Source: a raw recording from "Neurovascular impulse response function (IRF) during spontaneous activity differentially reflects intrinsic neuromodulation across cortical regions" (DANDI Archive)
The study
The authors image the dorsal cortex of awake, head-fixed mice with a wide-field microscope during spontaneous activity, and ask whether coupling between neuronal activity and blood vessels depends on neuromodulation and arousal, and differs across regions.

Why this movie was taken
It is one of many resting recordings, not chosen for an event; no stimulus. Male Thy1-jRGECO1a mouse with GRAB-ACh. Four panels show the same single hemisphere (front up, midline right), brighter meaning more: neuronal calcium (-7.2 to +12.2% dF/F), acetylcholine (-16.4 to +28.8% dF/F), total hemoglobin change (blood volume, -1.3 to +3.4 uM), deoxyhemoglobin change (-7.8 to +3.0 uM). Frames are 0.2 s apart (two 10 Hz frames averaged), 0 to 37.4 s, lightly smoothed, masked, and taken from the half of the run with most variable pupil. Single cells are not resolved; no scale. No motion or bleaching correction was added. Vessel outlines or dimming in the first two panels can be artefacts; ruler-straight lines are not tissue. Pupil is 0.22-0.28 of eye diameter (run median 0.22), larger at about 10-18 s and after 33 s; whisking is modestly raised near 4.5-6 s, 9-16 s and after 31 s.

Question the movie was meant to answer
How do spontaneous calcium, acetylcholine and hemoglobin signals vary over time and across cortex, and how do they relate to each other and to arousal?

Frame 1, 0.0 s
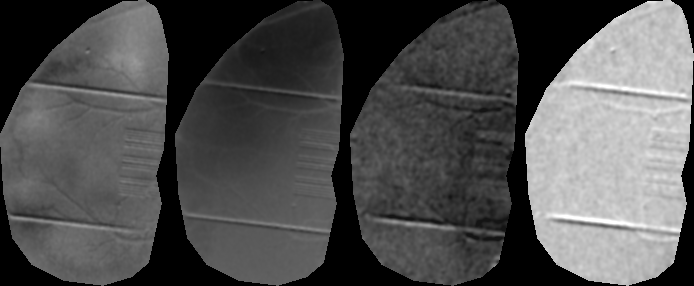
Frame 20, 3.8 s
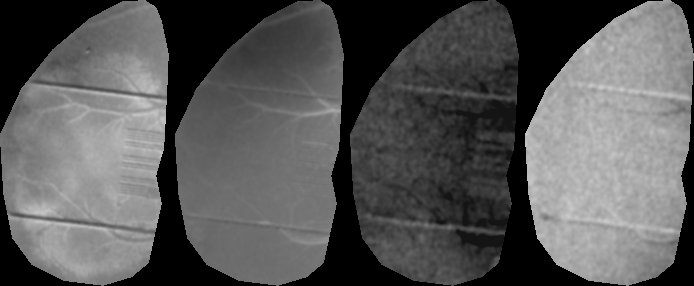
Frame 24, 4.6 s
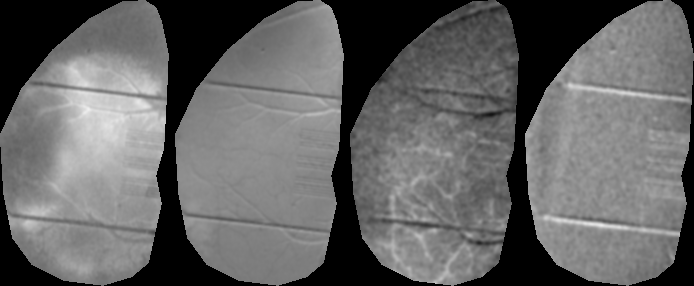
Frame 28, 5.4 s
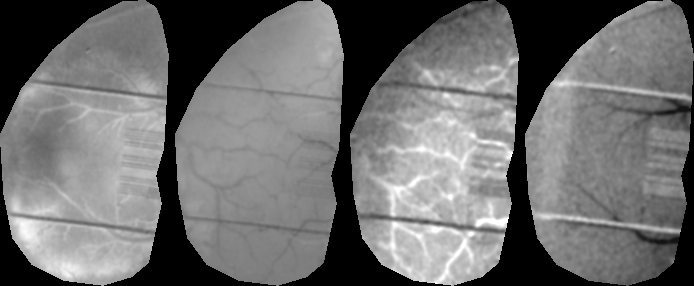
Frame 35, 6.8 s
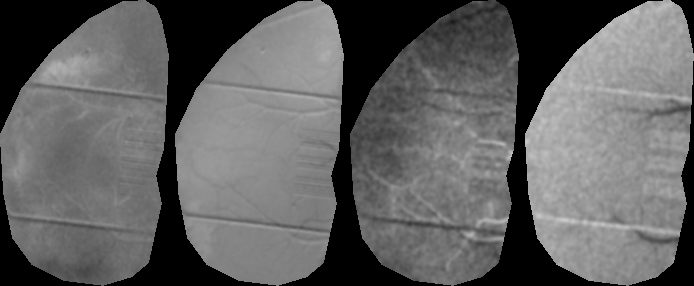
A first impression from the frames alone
The front-back acetylcholine gradient reverses with arousal state. Seen: frontal GRAB-ACh is the lowest at rest (0-3 s, 26-31 s) and the highest in arousal (about 12-16 s, 34-37 s). By the notes it swings about 45% dF/F against 16% posteriorly. Because dF/F is relative, this shows a larger swing, not lower resting acetylcholine. Established: basal forebrain projections are topographic, so regional release can differ. Inference: cholinergic drive may be weighted toward frontal cortex in arousal. Uneven sensor level, background fluorescence or optics at the front could do the same, although the notes say another run of this mouse lacked the gradient, which argues against a purely fixed cause.

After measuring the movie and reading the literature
Frontal acetylcholine swings more in most clips
In this clip the acetylcholine signal swings about 2.4 times more at the front of the cortex than at the back as arousal changes; 3 of 5 other clips lean the same way, but a second clip of the same mouse does not, and the cause was not tested.

Limits first. No mutant sensor, raw baseline image, axon recording, EEG or full run was available, so the cause is untested. The gradient is absent in 2 of 5 other clips, one from the same mouse, and weaker early in rises.

What is seen. ACh range falls from 40% dF/F at the front to 14% at the back with negligible clipping. Front minus back runs from -11.8 to +18.0% and follows pupil, r 0.89. The front exceeds the back in 14 of 15 swings and 5 of 5 large ones; ratio of 2 s changes 2.38, 2.05-2.61. The first reader's observation is right for this clip.

What 'reverses' is limited. One mode carries 95% of variance: a shared signal with more gain at the front, drawn around a run-wide zero. The dF/F zero can create the sign change by itself; it cannot create the unequal range. Nothing says frontal ACh is absolutely low at rest.

Does it generalise? 3 of 5 other clips favour the front (1.84, 1.76, 1.34); 2 of 5 also change sign. rec_16123993 (0.94) and the same mouse's rec_16124032 (0.87) do not. The front-back difference follows pupil strongly in 2 of 5 clips with pupil data. So this is common in these excerpts, not a rule about arousal.

Could optics do it? Blood dilates more at the back. Vessel-fitted correction lowers the slope from 2.54 to 2.12; assumed 4% and 8% per uM lower the 2 s ratio to 1.65 and 1.26. In the first 0.8 s of rises, before much blood change, the ratio is only 1.38, front leading in 5 of 7. By 4.2 s, with HbT still small, it is 1.82. Blood or slower frontal kinetics therefore probably contributes. A fixed sensor map alone is hard to square with the same mouse's other clip, where the back spans 48% rather than 16%, but focus differs.

Best explanation, inferred, about 55%: waking arousal drives larger ACh release frontally. Nearest opened paper, PMC13251989, reports larger movement-linked ACh in prefrontal than auditory cortex with GFP controls, so the core is a known kind. What is left as new is the map and its change between two runs of one mouse (1 of 1 mouse). Posterior reversal is not established: 0.78, 0.67-1.02. Drowsiness in that run is inferred from pupil.

The source paper was not found; only its abstract was read. Lohani et al. was closed to me and may plot this. Next: full runs with EEG, raw baselines and a mutant sensor.

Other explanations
(1) Blood absorption hiding the back signal or its later part: about 20% as main cause, likely a contributor. For: vessels darken in the ACh panel; HbT range is larger at the back (2.9 v 1.8 uM); ratio grows after HbT starts to rise in 2 of 3 large rises. Against: 2 s-change ratio here is 2.38, then 2.17, 1.97, 1.65, 1.26, 0.98 for assumed 1, 2, 4, 8, 15% per uM, whereas the vessel-pixel fit gave about 1% per uM; 3.0-4.2 s shows 13.0 v 7.1 with HbT -0.46 v +0.10 uM. That vessel fit may understate tissue. rec_16123986: slope 1.81 to 1.09 at 4%, 2 s ratio 1.76 to 1.35.
(2) Slower or sustained frontal kinetics of sensor or release, explaining the early 1.38: about 10%; no lag beyond one frame.
(3) Fixed sensor level, background, bone, window or focus: about 10% alone. Same-mouse absence and edge trimming argue against; focus visibly differs between those runs, so not excluded. A sharp-edged frontal-medial patch may be partly optical.
(4) Sensor saturation at the back: about 5%; ratio not significantly related to size or level (all p>0.07, few events).
(5) jRGECO1a crosstalk: unlikely; calcium SD is low where ACh SD peaks.

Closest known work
Nearest opened: PMC13251989 (Chambers et al. 2026 preprint, passages): GRAB-ACh photometry in awake head-fixed mice; face-movement ACh significantly larger in PFC than auditory cortex, visual between; absent with GFP and 405 nm. Same: frontal excess. Left as new: a continuous map, and its absence in another run of the same mouse.
PMC10238096 (passages): cholinergic axons share a state signal across dorsal cortex with some heterogeneity; it cites Lohani for decorrelation with movement. No sensor gain map in passages read.
PMC11177117 (passages): similar imaging system and sensors, ACh haemodynamic correction; no front-back comparison in passages read; same group is inferred.
PMC10661869 (Lohani et al. 2022): NOT readable; wide-field ACh, may already plot this.
PMC7758062: listing only, regional specificity of cholinergic fibres.

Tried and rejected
Front-back lag: within one 0.2 s frame. Ratio depending on event size or level: not significant. Baseline brightness from noise: uninformative, dominated by straight-line artefacts and vessels. Clipping: under 0.5%. Second component: 2.9%, partly vessel-shaped. Searches ran out. Processing: 8-bit scaling, 1 px smoothing and averaging of two 10 Hz frames cannot create a threefold regional range. The run-wide dF/F zero CAN create the sign change from unequal gain. Per-pixel F0 could create gain differences if background light differs. Each clip is a 37 s excerpt, four of six stated to be drawn from the more pupil-variable half, so chance of state coverage could produce differences between clips; whole runs were not available.

